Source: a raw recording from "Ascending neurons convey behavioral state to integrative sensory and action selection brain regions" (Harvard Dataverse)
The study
The authors screen ascending neurons, which project from the ventral nerve cord to the brain, in adult female Drosophila tethered on a spherical treadmill, comparing axon calcium signals with behavior.

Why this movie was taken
It is one of 50 driver-line videos; lines label different neurons and are not controls for each other. Top: one of six side-camera views, fly facing right. Bottom: simultaneous two-photon cross-section of axons in the neck connective. Cyan is OpGCaMP6f (calcium); red is tdTomato (activity-independent); overlap looks whitish. White outlines and magenta numbers (0–5) are burned-in axon ROI marks. Excerpt: 9.97 s at 30 frames/s (seconds 17–27 of a 150 s composite), chosen automatically from fluorescence traces. The two-photon image updates only about 2.3 times/s and is held in between. About 0.30 µm/pixel horizontally; vertical and camera scales unknown. A CO2 puff from a needle in front of the fly comes at 5.4–5.9 s (±0.2 s). The panel is noisy, compressed and not dF/F; speckle can hide small changes, and black margins are probably padding or motion correction.

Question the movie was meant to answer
Does fluorescence in any marked axon change, and if so, how does it relate in time to the fly's behavior or the puff?

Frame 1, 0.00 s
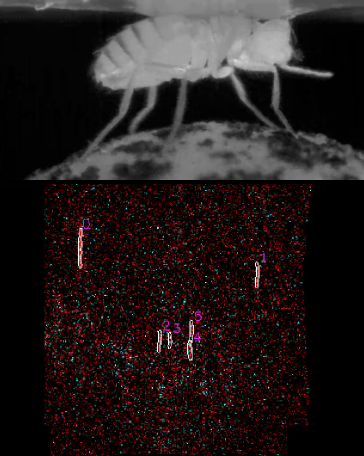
Ascending neurons have cell bodies in the ventral nerve cord, where the leg motor circuits lie, and send axons through the neck connective to the brain. They can tell the brain what the body is doing, such as walking, resting or grooming, or what its sensory organs detect. R85A11-Gal4 drives two reporters in a small set of these cells. OpGCaMP6f brightens when spikes let calcium into the axon, while tdTomato marks the axon regardless of activity, so a real response should raise GCaMP without a matching rise in tdTomato. The fly is tethered but can turn the ball with her legs, so axon calcium can be compared with her own movement and with a CO2 puff, an odour flies often avoid.

At the start, the fly stands with most of her legs planted on the ball, and one foreleg is probably held out ahead of the head. A single frame cannot separate a pause from one phase of a step or a grooming movement. The axons look quiet: tdTomato fills ROI 0 most clearly and shows in 1, 2, 4 and 5, with little in 3, and none has GCaMP clearly above the speckle. Low-level firing could still be hidden.

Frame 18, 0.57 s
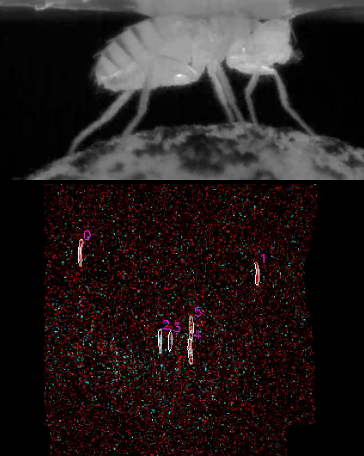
The fly switches from probable foreleg grooming to forward walking. The foreleg held out at the start was part of a movement: the forelegs draw in beneath the head, then both stretch ahead of it by about 0.2–0.27 s, while the other legs stay planted and the ball is almost still. Foreleg rubbing would look like this, though I cannot see clear repeated strokes. The forelegs then come down one after the other by about 0.47 s, and the ball surface begins to move toward her tail as the legs step and push. Her ventral nerve cord has probably moved the forelegs from grooming control into the walking rhythm shared by all six legs.

No marked axon shows a clear GCaMP rise: tdTomato still dominates in 0 and 1, and the faint GCaMP near 2 and 3 is within the speckle. Only about one new calcium image follows walking onset, and GCaMP can lag spiking, so a walking response is not ruled out.

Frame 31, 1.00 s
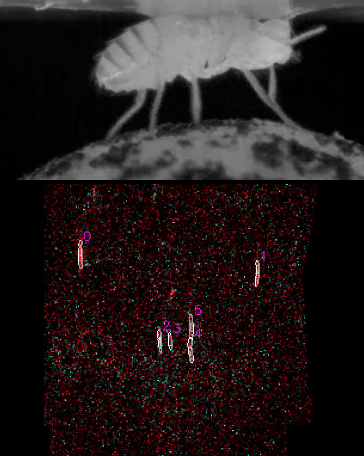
The fly's first forward steps give way to a turn, so her leg circuits are already steering as well as stepping. The ball rolls toward her tail until about 0.7 s, but this forward roll then nearly stops, and by 0.85–1.0 s the near side of the ball is carried toward her head while its crest moves less. That pattern means that she pivots toward the camera side. Her legs keep stepping through it: a foreleg swings ahead of the head at about 0.63, 0.80 and 0.93 s, with both forelegs down in between, and the middle and hind legs change position. The last swing goes highest, with the foreleg raised in front of the face at 1.00 s; this could belong to the turn, or be an exaggerated step or a reach.

One new calcium image arrives by 0.93 s. tdTomato in axons 0 and 1 is about as strong as before, without matching GCaMP, and GCaMP near 2 and 3 stays close to speckle. This weakens the case for a large, fast response to the first steps, but one image cannot exclude a small or slow one.

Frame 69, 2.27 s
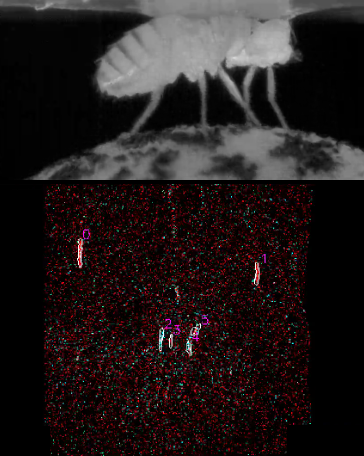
The fly settles into sustained forward walking, with her leg circuits cycling all six legs between swing and support. From about 1.1 s the ball rolls steadily toward her tail, at roughly 100–120° per second. A middle leg is lifted clear of the ball at 1.20 s, and a foreleg is extended ahead of the head at 1.20, 1.43, 1.63 and 1.83 s. The high foreleg swing seen at 1.00 s recurs at 1.63 s, so it was more likely an exaggerated step than a separate reach. Both forelegs are down at 2.07 s, but the ball keeps rolling, so this is a support phase rather than a stop.

Three new calcium images now cover walking. Axons 0 and 1 keep strong tdTomato without visible GCaMP, arguing against a large walking response in them. In the latest image, from 2.23 s, GCaMP is clearly stronger in axon 2, whose tdTomato has not risen, and slightly stronger in axon 4. This could be the start of a rise about one second into steady walking, but 4 and 5 also changed shape as tissue moved, and one noisy image cannot establish it.

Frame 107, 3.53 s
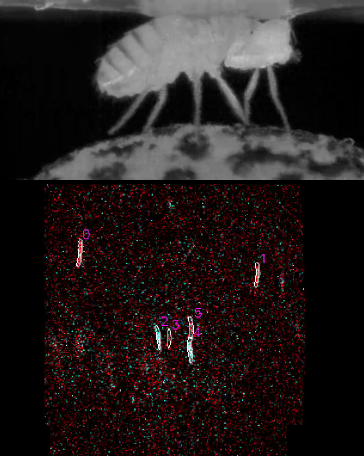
Axon 2, and probably axon 4, are becoming more active while the fly keeps walking forward. In axon 2 the GCaMP seen in the last note persists through both new calcium images and dominates its outline. In axon 4 it falls back in the first and returns in the second, where it overlaps tdTomato, so tissue movement bringing more of that axon into the plane could add to the brightening. Axons 0 and 1 keep tdTomato with no clear GCaMP, axon 3 stays faint and axon 5 is mainly tdTomato. A rise limited to some axons suggests that this line labels neurons with different signals.

Her legs still cycle: a foreleg reaches forward at 2.70, 2.90, 3.10 and 3.33 s, and a hind leg lifts far back at 3.33 s. At about 2.8–3.0 s forward progress slackens as the near side of the ball moves toward her head, a second brief turn toward the camera side, and then the tailward roll resumes. The rise appears about one second or more after steady walking began, so it could reflect ongoing walking, slow calcium build-up or another change in state. It precedes the CO2 puff, so the puff cannot be its cause.

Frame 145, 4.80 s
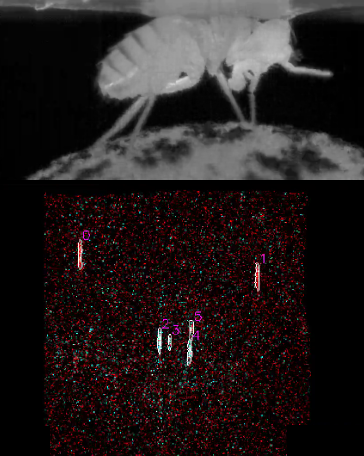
The fly extends her proboscis while she walks forward, so feeding-related motor circuits in her head are now active alongside the leg rhythm. The mouthparts begin to swell out beneath the head at about 3.7 s, stand clear by about 3.9 s and stay out to the end of the interval. Nothing in view shows food or contact with the ball, so the cause is unknown. Her legs keep cycling throughout: a foreleg reaches ahead of the head at 3.73, 3.97, 4.17 and 4.80 s, and the ball rolls toward her tail, fastest, near 190° per second, at about 4 s.

Axon 2 stays active through three new calcium images, so its signal looks more like a sustained state than a brief burst; it dips in the image from 4.00 s and recovers in the one from 4.43 s. Axon 4 stays mixed and weaker. Both rose before the proboscis came out, so proboscis extension cannot have started their rise. In the latest image, axon 3 also shows some GCaMP for the first time, and axon 5's tdTomato excess shrinks, but both need another image to confirm them. Axons 0 and 1 keep strong tdTomato without a clear GCaMP rise. GCaMP does not visibly follow single steps, but at about 2.3 images per second it could not resolve them. Axon 2 may carry walking or general arousal; steady walking cannot separate the two. The CO2 puff has not yet come.

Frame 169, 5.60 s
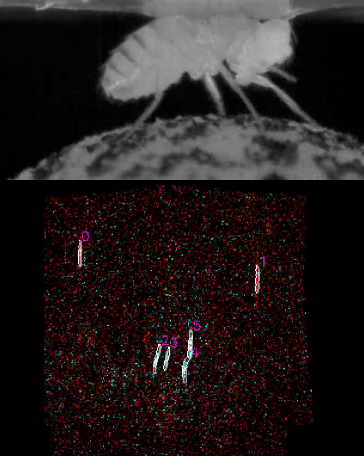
The fly abruptly reverses into backward walking at about 5.45 s, close to the start of the CO2 puff. The ball rolls toward her tail through 5.42 s, at over 100° per second, and within one or two frames its surface moves toward her head and keeps doing so to 5.60 s. Her leg circuits have therefore swapped the stroke, with planted legs now pushing forward: the feet bunch beneath the thorax at about 5.5 s and a hind leg is flung far back at 5.53 s. CO2 is often aversive, so this fits a retreat, but the puff time is known only to ±0.2 s and the jet itself could also have startled her. Moonwalker descending neurons are known to become active before backward walking (PMC6197219), but nothing here labels them. The proboscis stays out until the reversal and is shrinking back by 5.57 s.

Axon 3 was quiet again in the image from 4.87 s, so its earlier hint did not last. In the next image, shown from 5.30 s, GCaMP rises clearly in axon 3 and also in axon 5, both of which were low until now, while 2 and 4 stay active and 0 and 1 unchanged. Axon 3's tdTomato rises much less than its GCaMP, although the central axons have shifted and tilted together. Each image takes about 0.4 s, so this one may lie just before the puff or overlap it and the reversal.

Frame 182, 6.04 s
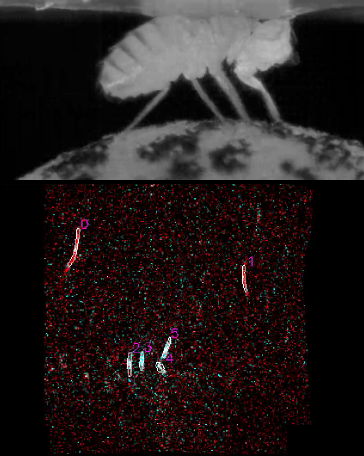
The fly backs away during the puff window and then brings herself nearly to a stop. The ball surface keeps moving toward her head from 5.60 to about 5.9 s, in bursts. From about 5.85 s its near side moves more than its crest, so she also pivots toward the camera side, and by 6.02–6.04 s the ball is almost still. Her legs reset accordingly: a hind leg stretches far behind at 5.80 s and plants, forelegs reach ahead at 5.67 and 5.77 s, and by 6.04 s the visible feet stand on the ball. The proboscis is fully withdrawn by about 5.8 s, so the fly drops a feeding-related action as she retreats.

The new calcium image, from 5.77 s, gives axon 3 its strongest GCaMP so far, with its tdTomato no higher, and axon 5 also brightens further. Axon 2 weakens, and 0 and 1 show no rise. The connective has deformed: the central axons shift together, 4 shortens, and 0 bends. This could contribute to the weakening of 2, but a shift alone should not raise GCaMP in 3 while its tdTomato stays level. Activity in 3 and 5 is therefore rising around the puff and the retreat. The two overlap, so the movie cannot say whether CO2, air movement, backward stepping or turning drives it.

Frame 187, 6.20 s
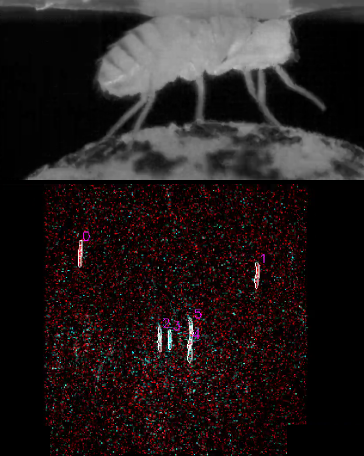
After retreating, the fly mostly pivots, with only a small last backward push. The ball is nearly still from 6.04 to 6.07 s while a hind leg lifts and reaches far behind her, and that leg plants by 6.10 s. From then to 6.20 s the near side of the ball moves toward her head farther than the crest does, which means that she turns toward the camera side, with one short backward pulse at about 6.15 s. A foreleg stays off the ball, raised before the face at 6.17 s. Turning away is a common follow-up to a retreat, but a single excerpt cannot show that it is aimed at escaping the puff.

One new calcium image, at 6.20 s, shows axon 3 again at its brightest, with GCaMP far above its tdTomato, while axon 5 stays raised and 2 and 4 are mixed. The connective has straightened and the axons are back in place, so axon 3's signal is not explained by the deformation in the previous image. Its high activity thus spans at least two images around the retreat and turn, whereas axons 2 and 4 are no stronger than during forward walking.

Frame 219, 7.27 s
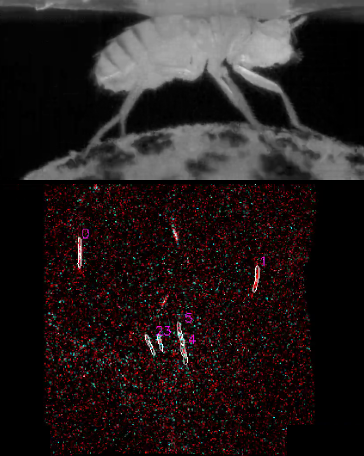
The fly does not sustain backward walking; she hesitates, staying almost in place as she creeps, rocks and turns. The ball rolls slowly toward her tail between about 6.2 and 6.7 s, so she edges forward again. From about 6.6 s most feet stay planted while the ball rocks: toward her head at 6.75–6.87 s, back toward her tail until about 7.03 s, then toward her head again, mostly on its near side, as she begins another turn toward the camera side. The middle feet are carried to and fro with the surface, which is a shift of stance rather than a stepping cycle. Her forelegs are the busy limbs: one is held straight ahead at 6.74 and 6.90 s, and one is raised steeply beside the head at 7.27 s. These could be searching or defensive reaches.

Two new calcium images show the activity in axon 3 declining. Its GCaMP is still clear at 6.63 s but much lower by 7.07 s, and axon 5 falls back from its peak. At 7.07 s the central axons also tilt, and two unmarked tdTomato-bearing streaks, probably other labelled processes, enter the plane, so movement adds to that drop. Axon 2 is weaker than during forward walking. Axons 0 and 1 still lack a clear GCaMP rise.

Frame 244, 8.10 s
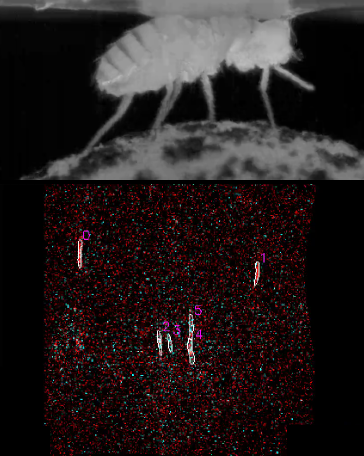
The fly resumes forward walking, ending a pause and turn of about a second and a half. She pivots toward the camera side until about 7.45 s, with the near side of the ball moving toward her head. The ball then rolls toward her tail, slowly at first and at about 180° per second by 8.0 s, so the leg circuits have returned to the forward stroke. A hind leg is lifted and folded at 7.84 s, and the supporting feet are swept toward her tail with the surface. A foreleg swings ahead at 7.40, 7.97 and 8.10 s and is planted in between, as in the earlier forward walk. Recovery within about two seconds shows that the puff interrupted walking only briefly.

Two new calcium images, from 7.50 and 7.93 s, show the central axons upright again and the unmarked streaks gone. Axon 3 nevertheless stays far below its peak, with only a weak, mixed signal in the second image, so most of its decline is probably falling activity rather than tissue movement. Axon 5 is still mixed, above its early level, and axons 2 and 4 are mixed and modest. Axons 0 and 1 still carry mainly tdTomato. Axon 3's rise therefore lasted only about two seconds around the puff, the retreat and the turn.

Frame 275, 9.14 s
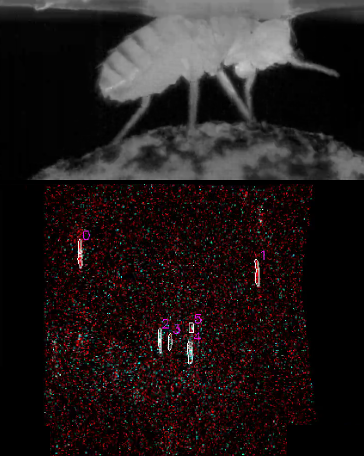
The fly walks forward briskly again, with the ball rolling toward her tail at roughly 100–180° per second throughout. Surface patches travel from beneath her head to beneath her abdomen, and the planted feet are carried back with them. A hind leg folds off the ball at 8.27 s and swings, and middle feet land well forward at 8.44, 8.60 and 9.14 s, as expected at the start of forward support. The forelegs alternate, one reaching ahead every 0.1–0.2 s and then planting, so they step rather than hold a posture. From about 8.8–9.0 s the proboscis starts to emerge beneath the head, so the feeding-related action also returns once walking is restored.

Two new calcium images, from 8.37 and 8.83 s, show strong GCaMP again in axon 2, and axon 4 recovers in the second. In axon 2 the signal is higher than during the retreat and pause, so it fits forward walking better than a retreat signal, though the connective also bends at 8.37 s. Axon 3 is back at its early, dim level, and axon 5 returns to mainly tdTomato as its outline shrinks by 8.83 s, a change to which tissue movement may add. Axons 0 and 1 still show no clear GCaMP rise.

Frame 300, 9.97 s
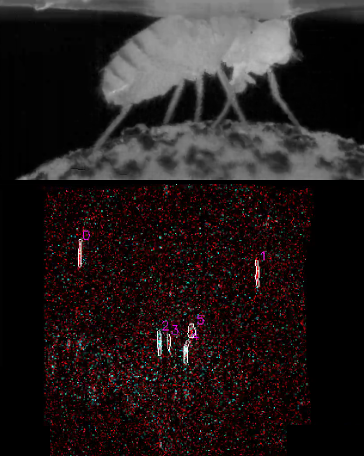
The fly is still walking forward at the end, about four seconds after the puff, with her proboscis extended again. The ball rolls toward her tail at about 120–170° per second, its patches passing from head to abdomen. The legs cycle as in the first walk: a hind leg and a middle leg lift at 9.27 s, and the forelegs take turns reaching ahead and planting. The proboscis lengthens through the interval and is fully out at 9.97 s, much as it was before the puff, so the behaviour interrupted by the puff is restored.

Two new calcium images, from 9.27 and 9.70 s, keep GCaMP in axon 2 and a mixed signal in 4. Axon 3 stays dim and axon 5, whose outline is larger again, carries mainly tdTomato, so both are back near their early state even with the proboscis out. Axons 0 and 1 remain mainly tdTomato. Two patterns therefore stand out: a lasting rise in axon 2, and less surely 4, that began during forward walking before the puff, and a transient rise in 3 and 5 around the puff and retreat. The first probably reflects walking or arousal. The second cannot be assigned to CO2, air movement, backward stepping or turning from a single event.

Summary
Ascending neurons carry information from the ventral nerve cord, which drives the legs, to the brain. Here OpGCaMP6f reports calcium in their neck axons, and tdTomato helps separate activity from tissue movement.

The fly probably grooms her forelegs, takes first steps forward at about 0.45 s, turns, and walks forward steadily from about 1.1 s. The axons look quiet at first. Axon 2, and less surely axon 4, show more GCaMP from 2.23 s. From about 3.9 s she also extends her proboscis. Axons 0 and 1 keep tdTomato without a clear GCaMP rise throughout.

CO2 comes at about 5.4–5.9 s. At about 5.45 s the ball reverses and she backs up until about 5.9 s, withdrawing the proboscis. She then turns, creeps and rocks almost in place until about 7.45 s, and walks forward again to the end, with the proboscis out once more from about 9 s. The retreat is probably avoidance. Axons 3 and 5 brighten from the image at 5.30 s. Axon 3 is brightest at 5.77–6.20 s and falls back by about 7–8.4 s, even with the connective upright; axon 5 is near its early level by about 9 s.

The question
Yes, with two time courses. GCaMP rises lastingly in axon 2, and probably in 4: compare 0.00 s with 2.27, 3.53 and 9.97 s. This begins about one second into steady forward walking and before CO2. In axon 2 the signal is lower on average during the retreat and pause and higher again in the second forward walk.

GCaMP rises transiently in axon 3, and less securely in 5, around the puff, the backward walk and the turn: compare 4.87, 6.20 and 8.37 s. In 3 the tdTomato does not rise with it at the peak, so movement is an unlikely cause. Axons 0 and 1 show no clear rise. With one puff and 2.3 calcium images per second, the movie cannot separate CO2, air movement, backward stepping and turning as the cause, say whether the rise starts just before or after the puff, or prove that CO2 caused the retreat. With no rest after walking began, it also cannot separate walking from arousal in axon 2.

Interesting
First, axons 2 and 4 are raised during forward walking, while 3 and 5 are raised together around the puff and retreat. The line may label at least two cell types besides the unresponsive axons 0 and 1. I am fairly sure that axon 3 differs from axon 2, and less sure of the pairing, because 4 and 5 touch and change shape. Single-cell labelling and separate recordings would test it.

Second, axon 3's burst could signal the puff, the backward walk or the turn. Earlier turns at about 0.9 and 2.9 s brought no such burst, which argues against turning alone. Puffs of CO2 and of plain air, and backward walking triggered optogenetically without a puff, would separate these causes.

Third, she extends the proboscis during forward walking, withdraws it as she retreats, and extends it again about three seconds later. I am sure of the sequence but not that the puff caused it. It does not match any axon: axon 2 rose before the first extension, and 3 was dim during the second. Repeated puffs timed to proboscis extension would show whether retreat suppresses it.

